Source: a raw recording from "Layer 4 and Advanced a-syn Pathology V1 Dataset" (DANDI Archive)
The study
Alpha-synuclein preformed fibrils, which seed Lewy-like aggregates, were injected into mouse primary visual cortex (V1), and neuronal calcium was imaged there in vivo. Scnn1a-Cre:GCaMP8s mice were imaged 3-6 months after injection to follow layer 4; Thy1-jRGECO1a mice were used for an advanced stage.

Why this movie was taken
It is one of many runs in the collection, not picked for its content, and may be uneventful. It shows live mouse 1461 in a spontaneous activity run, 4 months after injection; the file does not say whether this mouse got fibrils or was a control. Two-photon imaging of GCaMP8s, targeted mainly to layer 4 excitatory neurons; it brightens when they fire and does not label aggregates. Left: fluorescence, fixed contrast. Right: same field, dF/F against each pixel's 30th percentile in this clip, 0% (black) to +60% (white); fine speckle is noise, embossed edges are tissue motion. Imaging rate 10 Hz, 4 raw frames averaged per frame (0.4 s apart), 0 to 59.6 s, an excerpt (raw frames 2101-2700 of 3000). Frames were rigidly aligned and smoothed; bleaching was not corrected. Scale not recorded; the picture may be rotated or mirrored.

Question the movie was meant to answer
What spontaneous calcium activity, if any, do the labelled V1 neurons show during this minute, and where and when in the field?

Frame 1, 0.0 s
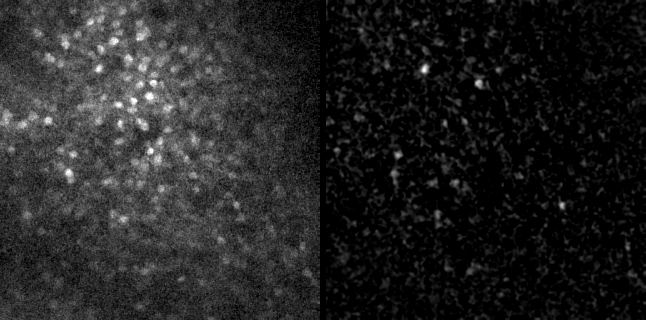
The layer 4 excitatory neurons of this mouse's V1 are in a sparse firing state, with only a few cells active while most sit near baseline. These neurons normally receive visual drive from the thalamus, amplify it through recurrent excitation under fast local inhibition, and pass it mainly to layer 2/3. Without a stimulus, their spikes come from ongoing thalamic and cortical input, which shifts with arousal. Each spike opens voltage-gated calcium channels, and GCaMP8s brightens as it binds the calcium that enters. Its decay outlasts the spike, so a 0.4 s frame reports recent firing, not single spikes.

Labelled somata are densest in one patch of the field and thin out around it, probably because of uneven expression, optics or the angle of the plane through layer 4. Their raw brightness mixes expression with resting calcium, so dF/F is the better guide to firing: two compact, soma-sized signals stand out near the dense patch and another lies well away from it, with several fainter candidates close to noise. No field-wide rise suggests a population event.

Fibril-seeded alpha-synuclein, a presynaptic protein, could alter transmission or excitability, but this mouse's treatment is unknown. The run asks which cells fire, when, and whether together.

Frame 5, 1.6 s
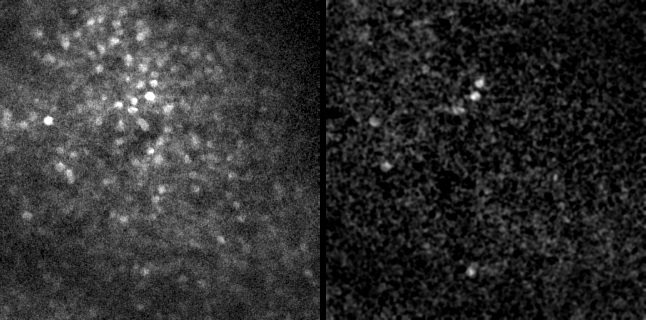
A new set of layer 4 neurons becomes active while some earlier ones fall quiet, so activity passes among a few cells and most somata stay near baseline. One neuron in the dense patch fades over about 1.2 s, consistent with calcium clearance and GCaMP8s unbinding after its firing stopped. Another dips, then recovers and stays bright, which suggests renewed firing. By 1.6 s its close neighbour has also lit up, as have two somata to one side of the patch and one far from it that had been faintly visible beforehand. Shared input or local recurrent excitation could explain this near-coincidence, but chance is not excluded.

A weak, diffuse rise of about 9% appears across the field from 1.2 s and persists to 1.6 s. Steady somata and the dim tissue around them brighten by nearly the same fraction. Calcium in neuropil (axons and dendrites) should instead add to the background and leave somatic contrast alone, so a change in excitation or light collection is more likely, although a rise shared by all labelled cells is not excluded.

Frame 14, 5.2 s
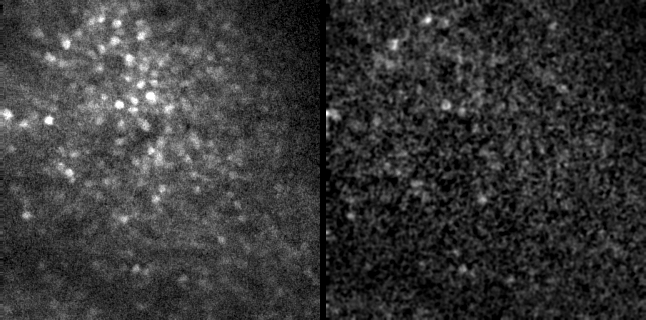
Activity keeps passing between small sets of layer 4 neurons. The close pair in the dense patch fades unevenly after about 2 s and is near baseline by 5.2 s. Isolated GCaMP8s transients usually decay faster than this, so the pair probably kept firing at a falling rate. Their parallel decline fits shared input, though a focus change could dim both.

Meanwhile the very bright soma to one side of the patch rises around 2.8 to 3.2 s, then subsides. A neuron beyond the patch's upper margin stays active from about 2.8 s. The distant active cell fades as its immediate neighbour takes over by 4.0 s, and by 4.8 s another neuron beside the patch has switched on. This staggered order argues against one synchronous volley, but does not show that one cell drives the next.

The diffuse signal falls by 2.4 s, stays slightly raised, and climbs again from 4.4 to 5.2 s. Somata and background again change by the same fraction, so this is probably brightness of imaging rather than neuropil. At 4.8 s the tissue also slips slightly sideways, so the mouse may have moved, which could link brain movement or arousal to the new signals.

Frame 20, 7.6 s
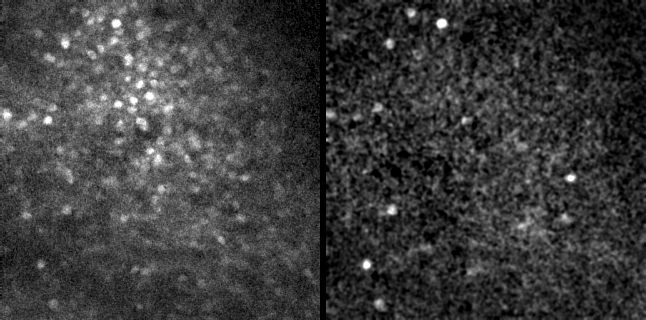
Layer 4 recruits more strongly active neurons than at 5.2 s, but in steps and far apart. Two cells on opposite sides of the sparse outer field come on at 5.6 s, brighten until about 6.4 s and stay bright through 7.6 s. GCaMP8s rises well within one frame after a spike, so this climb and plateau suggest repeated firing. Near 6.8 s a second set joins: one soma at the top of the dense patch, one at its lower edge and two in the periphery. The lower-edge cell is already fading by 7.6 s, while the top cell stays bright.

The recruitment falls within a period, from 4.8 s on, when the tissue sits slightly displaced sideways, as if the mouse had moved. In other mice, running raises firing in V1 layer 4 excitatory neurons [PMC5030095], so shared behavioural drive is plausible. Movement can also shift the focal plane and brighten some structures while dimming others [PMC7318612], and behaviour was not provided here.

The diffuse signal eases after 5.2 s without returning to baseline, then climbs across the whole field to its highest level so far at 7.6 s. No region falls clearly below baseline, so there is no sign of opposite changes from tissue tilt.

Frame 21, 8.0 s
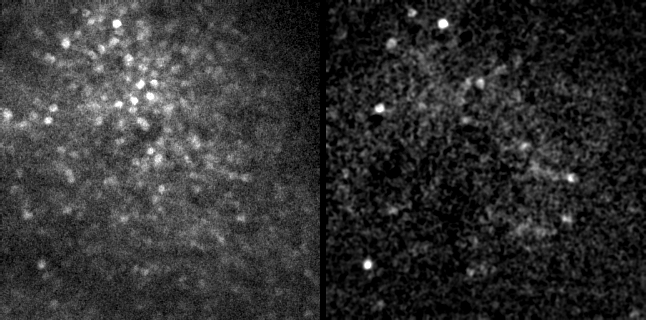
Layer 4 swaps part of its active set within 0.4 s, while a few cells keep firing. A soma to one side of the dense patch, close to the very bright cell there, goes from faint to strongly active, also in raw fluorescence, which suggests a fresh burst of spikes. Weaker rises appear in a neuron within the dense patch and another below it.

Two peripheral cells that had joined near 6.8 s drop most of the way to baseline, as expected if spiking stopped and GCaMP8s was releasing calcium. The soma at the top of the patch and one of the two sustained outer cells stay bright, so they probably keep firing; the other sustained cell, on the opposite side, dims.

A faint strand now runs from that dimming cell toward the patch. It could be an active dendrite or neuropil, but the tissue has shifted slightly and the diffuse signal has dropped across much of the field, so movement may contribute to the strand and to the weaker changes.

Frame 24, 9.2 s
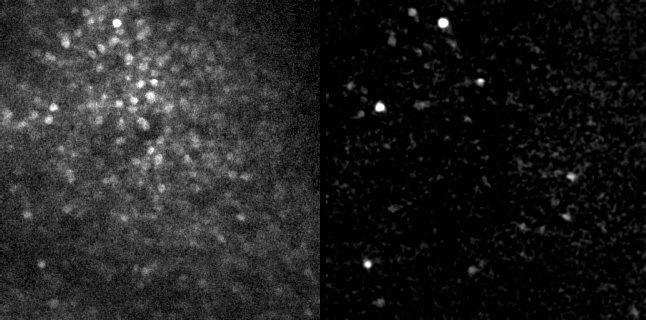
One layer 4 neuron in the dense patch adds a brief burst while three others keep firing. Its weak rise at 8.0 s becomes strong by 8.4 s, holds through 8.8 s and is falling at 9.2 s. Its closest neighbours do not rise with it to any comparable degree, so this looks like selective drive to one cell rather than local recruitment.

The soma at the top of the patch and the one beside the very bright side cell stay near maximum, longer than an isolated GCaMP8s transient should last, which suggests continuing spikes. The sustained outer cell also persists; it looks slightly weaker at 9.2 s, but the whole field has dimmed then, so its rate need not have dropped.

The weak signal below the patch and the strand from the opposite outer cell shrink from 8.4 s, favouring movement or a brief neuropil fluctuation over sustained firing. By 9.2 s the field is about 13% dimmer than its peak at 7.6 s. Steady somata and background fall by the same fraction, which fits a change in imaging brightness better than withdrawn neuropil input, and would exaggerate the dimming of faint cells.

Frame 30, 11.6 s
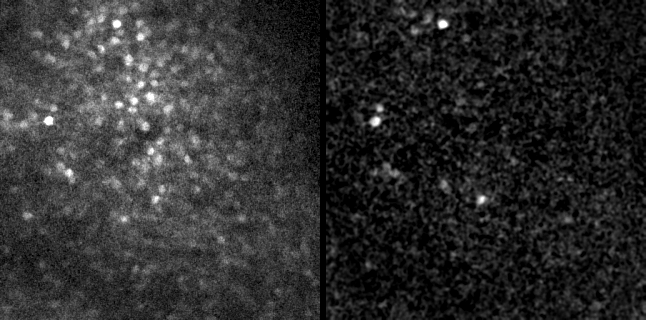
Firing passes between neighbouring layer 4 neurons in the pair beside the dense patch. The recently recruited soma fades over about 2 s, while the adjacent very bright cell recovers in raw fluorescence by 10.0 s, exceeds its dF/F baseline at 10.4 s and is strongest at 11.6 s. Such opposite changes could mean separate drive or local competition through inhibition. However, the tissue slips back from its sideways displacement at about 9.6 s, so a small return of the focal plane could brighten one cell and dim the other. The very bright cell's raw recovery precedes any dF/F signal, so its 30th-percentile baseline is probably raised by frequent firing, and dF/F understates its activity.

The brief burst in the patch is near baseline by 10.4 s, and the sustained outer cell fades in steps until 11.6 s, consistent with falling spike rates. The top cell still fires. A soma at the patch's lower margin switches on at 10.8 s and strengthens through 11.6 s.

The diffuse signal recovers from 10.0 s onward, scaling somata and background together, so imaging brightness explains it better than returning neuropil input. The weakest new cells remain uncertain.

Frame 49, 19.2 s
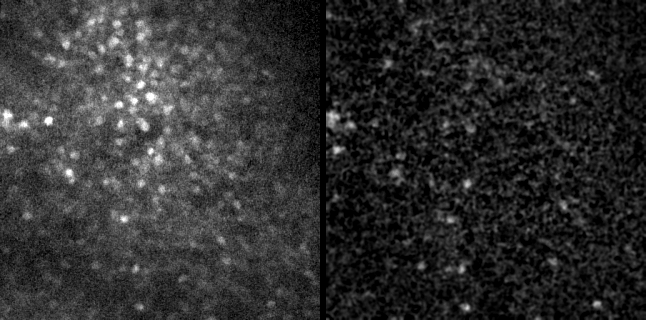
Layer 4 loses its strongest firing in and around the dense patch, and weaker, longer-lasting activity builds in neurons toward the field's edges. The lower-margin cell is almost back to baseline by 12.8 s, a short burst at most. The top cell declines slowly and is near baseline by about 15 to 17 s, as expected if its spiking tapered off before GCaMP8s calcium cleared; the very bright side cell subsides to a weak, fluctuating signal.

A soma below that side pair strengthens by 12.8 s and stays moderately active to 19.2 s, so it probably keeps firing, while one cell in the patch rises only weakly around 14.0 to 14.8 s. One far-corner neuron comes on at 14.4 to 14.8 s and others near the lower edge from about 15.6 s. A cluster at the margin beyond the side pair assembles in steps: one cell from 16.4 s, a second soon after, a third by 19.2 s, in raw fluorescence too. That stagger suggests loosely shared drive at most.

The lower-edge neurons climb over several seconds and then hold. Tonic low-rate firing could do this, but so could slow focus drift. The diffuse signal rises and falls without a clear population event.

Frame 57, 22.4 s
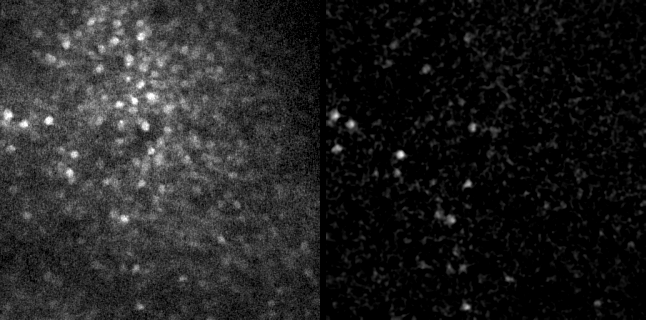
Layer 4 firing concentrates in a few neurons to one side of the dense patch. A soma next to the moderately active cell below the side pair goes from faint at 19.2 s to its strongest by 20.4 s and is still bright at 22.4 s. It brightens in raw fluorescence too, so it has probably fired repeatedly. That neighbour shows no matching rise, which argues against a movement artefact and for cell-specific drive.

Two neurons, one in the patch and one below it, strengthen together at 20.8 to 21.2 s and drop by 22.0 s, as if shared input added a brief burst; two coinciding cells could still be chance. The margin cluster stays active, but its members trade strength: the inner cell leads around 21.2 s and the outer one at 22.0 s, so any shared drive there is not locked in time.

The far-corner neuron fades gradually. The diffuse signal falls by 22.4 s over the whole field, steady somata included, so an imaging-brightness change is likelier than less neuropil input and could make faint cells look dimmer.

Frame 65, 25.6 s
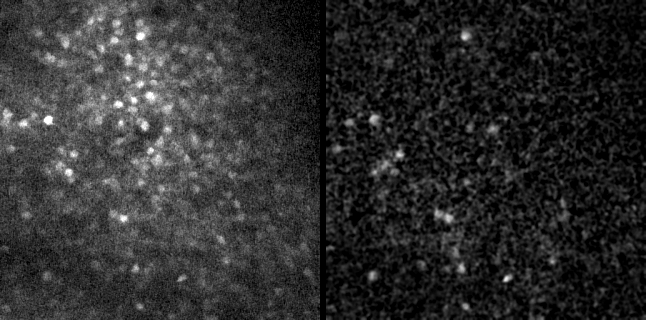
Layer 4 firing leaves the margin cluster and moves to the top of the dense patch and back to the very bright side cell. A soma at the top of the patch is weak at 22.4 s, clearly active by 23.6 s, and still bright at 25.6 s, longer than an isolated GCaMP8s transient should last, so it is probably firing repeatedly. It lies beside, and is not the same neuron as, the top cell that fired from 6.8 s until about 15 s. The margin cells fade over 2 to 3 s and at different times, consistent with spiking that tapers off cell by cell. As they fade, the very bright side cell brightens from 25.2 s, in raw fluorescence too; this exchange could be chance.

The recently recruited cell below the side pair weakens unevenly. Its neighbour does rise now, near 22.8 to 23.6 s, then fades, so their activity is not wholly independent. By 25.6 s a patchy streak beside them may be small somata or active processes.

The pair below the patch keeps firing, while two lower-edge neurons strengthen from about 24 s. The diffuse signal returns, raising somata and background alike, so it probably reflects imaging brightness; the streak and faint cells stay uncertain.

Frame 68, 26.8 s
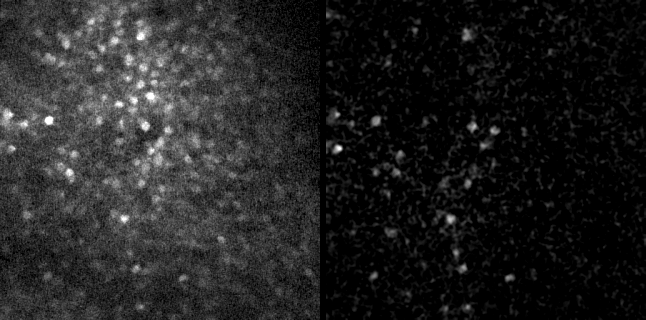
Layer 4 firing returns to the dense patch and the margin while the diffuse signal falls. One neuron low in the patch strengthens from 26.0 s, peaks at 26.4 s and is fading by 26.8 s, just as a close neighbour lights up in dF/F and raw fluorescence, with a fainter signal beside them. The stagger could reflect shared input reaching cells at different times, local recurrent excitation or chance. A margin neuron near the earlier cluster climbs over about 0.8 s and stays bright, suggesting repeated spikes, and a second margin cell joins by 26.8 s. These rises oppose the diffuse drop, so general brightening cannot explain them.

The top cell fades, as if its firing tapered off, while the very bright side cell stays active. In the pair below the patch, one neuron falls near baseline as its partner persists, so their drive is not fully shared. The streak below the side pair now resolves into separate spots matching somata, favouring several cells over one process.

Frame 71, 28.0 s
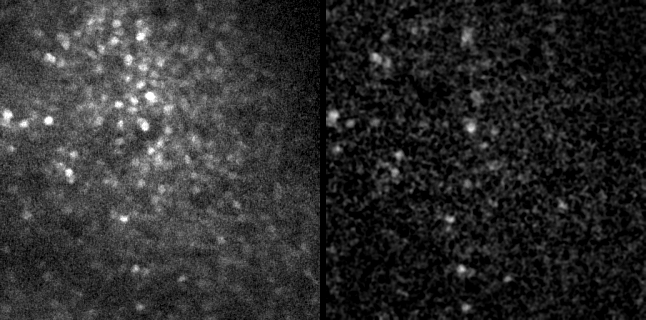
Layer 4 firing persists in one neuron low in the dense patch and passes to other cells nearby and at the field's edge. The neighbour that lit up at 26.8 s strengthens by 27.2 s and stays bright to 28.0 s, so it probably keeps spiking, while the cell active just before it declines. Their staggered activity does not become a sustained local event.

At the margin, the cell that climbed earlier fades over about 0.8 s as the second strengthens by 28.0 s, also in raw fluorescence, again suggesting separate timing. Two adjacent somata beyond the patch's upper side appear weakly at 27.6 s and brighten at 28.0 s, perhaps through shared input. The neuron below the patch that burst near 21 s flares again at 27.2 s, then fades, consistent with another brief burst.

The diffuse signal returns from 27.6 s, with somata and background brightening together, so imaging brightness is its likeliest source. It could exaggerate faint rises, such as the top cell's slight recovery, but cannot explain the cells that dim.

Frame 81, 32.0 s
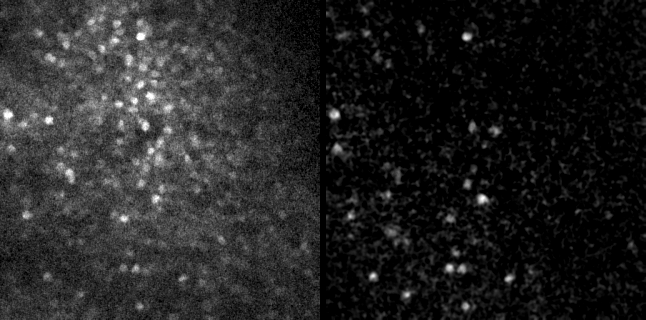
Layer 4 sustains firing at the field's margin and lower edge, while cells in the dense patch fire in shorter episodes, and the number of active neurons grows. The second margin neuron is near maximum at 28.8 to 29.2 s, weaker at 30.0 s, strong again at 30.8 to 31.2 s and lower by 32.0 s, suggesting repeated bursts. A margin neighbour peaks at 30.0 to 30.4 s instead, so any shared drive is again not locked in time.

The low-patch cell weakens after 28.0 s and flares again at 30.4 to 30.8 s, so its firing was not sustained. By 32.0 s the soma at the patch's lower margin that burst near 11 s has switched on again, in raw fluorescence too, and the top cell is compact and strong. Near the lower edge, one neuron rises from 29.2 s and stays active, and two adjacent somata are both active by 31.2 s.

The diffuse signal swings by several percent, but somata and background swing together. The low-patch flare and the top cell's activity remain when that common change is allowed for, so neither depends on it.

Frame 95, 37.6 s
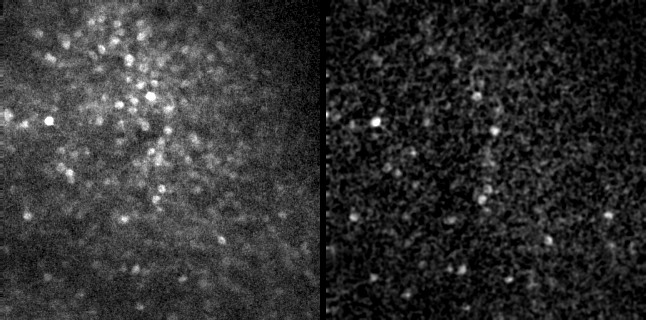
Layer 4 reaches its broadest recruitment so far, then shifts its strongest firing from the top of the dense patch and the margin to persistent cells lower down and at the side. From about 31 to 37 s, 12 to 16 of the 67 most active somata are up at once, against 2 to 5 around 12 to 16 s. The top cell weakens in steps and is near baseline by about 36 s, and the margin cells are weak by 34.4 s, as expected if their spiking tapered off. The soma at the patch's lower end stays strong from 32.0 to 35.6 s, then weakens. Another in the lower patch builds gradually to a peak near 36 s and remains active. Both persist while the diffuse signal is low and high, so it cannot explain them.

A neuron at the patch's upper side is active from 34.0 to 36.8 s. The very bright side cell shows weak dF/F from 34.0 s and surges by 36.8 to 37.6 s, probably a renewed burst.

At 37.6 s, two distant outer cells, one mid-patch cell and a neighbour of the lower-end cell stand out together. The tissue slips sideways from 37.2 s, so drive shared with a movement of the mouse is possible, but a focal shift could also contribute.

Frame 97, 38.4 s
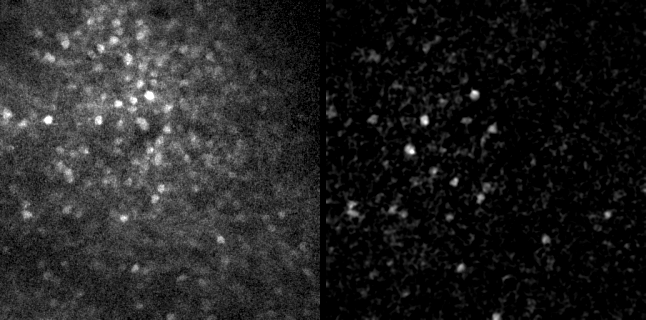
Layer 4 firing moves from the very bright side cell to two neurons between it and the dense patch. The side cell drops from its surge to a weak dF/F signal within 0.8 s, as expected if its burst ended and GCaMP8s released calcium quickly, although its high baseline could hide continued spiking. The cell nearest the patch is faint at 37.6 s, strong by 38.0 s in raw fluorescence too, and still bright at 38.4 s. The second already begins to rise at 37.6 s but climbs more slowly and reaches full strength at 38.4 s. The two therefore overlap rather than fire in sequence, which fits common input, though chance is not excluded.

The mid-patch cell noted at 37.6 s strengthens, whereas the lower-end cells and both outer cells weaken but persist. They outlast the diffuse rise, so brightening alone did not create them, yet their divergence argues against sustained shared drive.

The diffuse signal falls sharply, with steady somata and background dropping by a similar fraction, so an imaging-brightness change is likelier than less neuropil input. The strong rises oppose it; several faint spots below them, new or growing at 38.4 s, remain uncertain.

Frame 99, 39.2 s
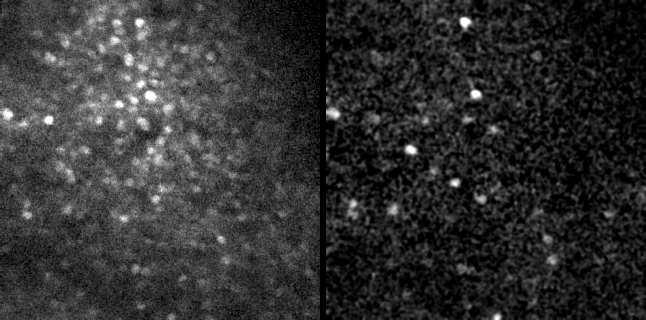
Layer 4 adds firing at the top of the dense patch and the field's margin, while the two neurons between the side cell and the patch diverge. The one nearer the patch drops to a weak signal by 38.8 s, consistent with a short burst and rapid calcium clearance, but its partner strengthens and stays bright through 39.2 s, probably still spiking. Any shared drive that recruited them therefore did not hold them together.

A soma at the top of the patch and a margin neuron both switch on within one frame, at 38.8 s, in raw fluorescence too. This top soma is a different neuron from the two seen earlier. Common input could link such distant cells, as could chance. The mid-patch cell dips slightly then, but is strong again by 39.2 s, suggesting renewed firing. One of the uncertain spots from 38.4 s strengthens into a compact soma in the same frame, so it was probably real activity, and a soma near the patch's lower end also reaches full strength.

The diffuse rise at 39.2 s, again common to somata and background, follows these onsets and cannot explain them, but leaves a faint new outer cell uncertain.

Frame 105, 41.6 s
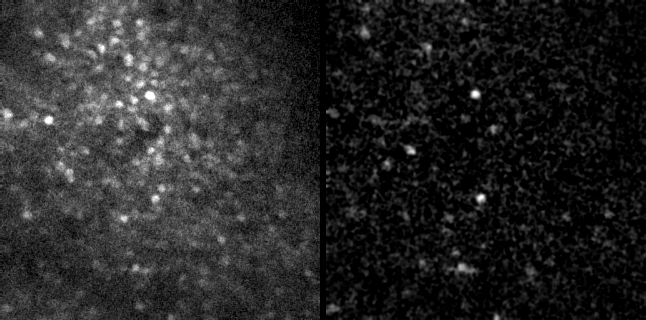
Layer 4 thins to a few strongly active neurons, as several bursts end at different times and one cell fires again. The soma at the top of the dense patch fades from 40.0 s and the margin neuron is weak by 40.0 s, so their joint onset did not become sustained co-firing. The partner between the side cell and the patch stays bright until 41.2 s, probably through repeated spikes, then drops within 0.4 s. The mid-patch cell keeps firing; a soma just above it joins only at 40.0 to 40.4 s.

Near the patch's lower end, one neuron strengthens by 39.6 s as its neighbour stays active, and both weaken from 40.4 s. Shared input could link them, but only the first flares again at 41.6 s, suggesting a separate burst.

The diffuse signal falls after 40.0 s, in somata and background alike, so imaging brightness is its likeliest source; it could deepen the faint cells' losses but cannot explain the late flare. A lower-edge pair also strengthens against it from 41.2 s. The tissue is again displaced sideways through most of this interval, so part of the turnover may accompany movement of the mouse.

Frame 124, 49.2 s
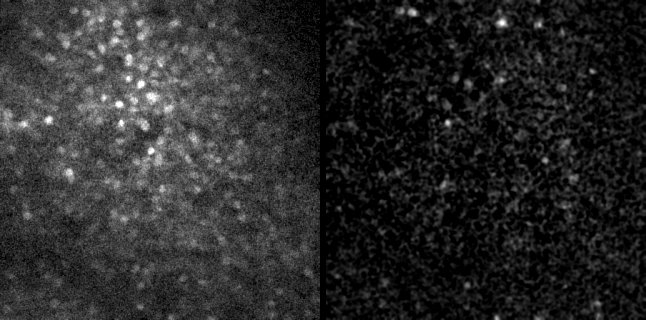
Layer 4 ends its sustained firing in the dense patch, and activity moves to brief bursts in outer cells and at the patch's upper end. One of the two outer cells that fired strongly from 5.6 to 10 s fires again at about 42.4 to 43.6 s. The mid-patch cell is still strong at 42.8 s and fades over several seconds to near baseline by about 47 s; the lower-end cell also fades. The field dims from 43.2 to 44.0 s, bright and faint structures alike, which makes these losses look more abrupt than they are. Both cells stay low when brightness returns by 47.6 s, so their spiking probably did taper off. Only a few somata are active around 43 to 46 s, a lull after the earlier recruitment.

An adjacent pair to the lower side brightens at 44.4 to 46 s. A far outer neuron comes on at 44.4 s, peaks at 45.6 s and then weakens, consistent with a short burst. A soma at the patch's upper end starts at 46.0 s, is very strong by 46.4 to 46.8 s, in raw fluorescence too, and fades through 49.2 s as a close neighbour appears weakly. Another upper cell is clearly active by 49.2 s.

One patch soma builds from 46.8 to 49.2 s, suggesting repeated spikes. Several faint signals rise only with the common brightening and stay uncertain.

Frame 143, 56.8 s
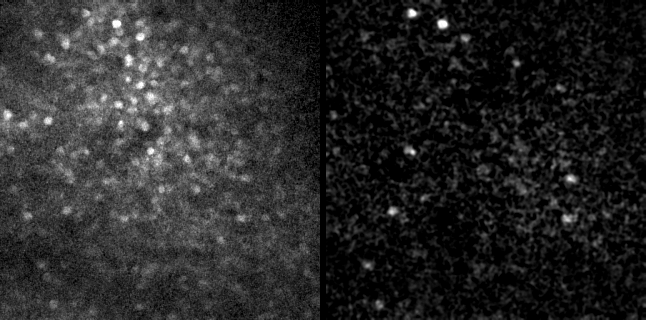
Layer 4 passes through another brief lull, then brings back several neurons that fired together earlier in the minute. By 50.4 s the upper-end cells have faded and the patch soma is weak. That soma strengthens again at 51.6 s while the field is still dim, suggesting renewed spiking. Margin neurons come on from 51.6 s, one strongest at 54.4 to 55.2 s, and two outer cells by 52.8 s; one then weakens while the other peaks near 53.6 s.

From 54.4 s the soma at the top of the patch that was active from 6.8 s until about 15 s fires strongly again, and its upper-end neighbour flares by 55.6 s. The neuron between the side group and the patch that fired at 38 to 41 s is bright too. At 56.0 to 56.4 s the two sustained outer cells of 5.6 to 9 s, and two peripheral cells that had joined them, all fire again. So this is a returning set, not a new one.

The tissue is displaced sideways from 54.4 s, as it was in both earlier periods. The mouse may have moved each time, with arousal or running recruiting the same cells; a repeated focal shift is the main alternative. The margin quiets by 56.8 s.

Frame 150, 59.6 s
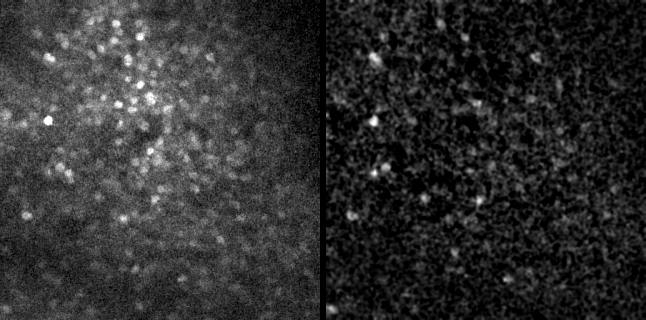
Layer 4 moves its firing from the upper end of the dense patch to neurons on its side and lower margin. The upper-end pair fades from 57.6 s as a close neighbour strengthens briefly, consistent with bursts ending at different times. The neuron between side group and patch also falls silent by 57.6 s, and the returning outer cells dim.

A soma beyond the patch's upper side turns on at 57.2 s and stays active to the end, probably through repeated spikes. The very bright side cell brightens in raw fluorescence by 57.6 s but is clear in dF/F only from 59.2 s, again fitting a baseline raised by frequent firing. Of two somata below it, one is raised from 57.2 s and the other builds from 58.8 s, so shared input is possible but loose. The soma at the patch's lower margin climbs gradually. The fluctuating diffuse signal does not track these steady rises.

The minute shows sparse, rotating activity, with loose local co-firing and a subset of cells that returns when the tissue shifts. No volley recruits the whole field at once; without the mouse's treatment, none of this can be tied to alpha-synuclein.

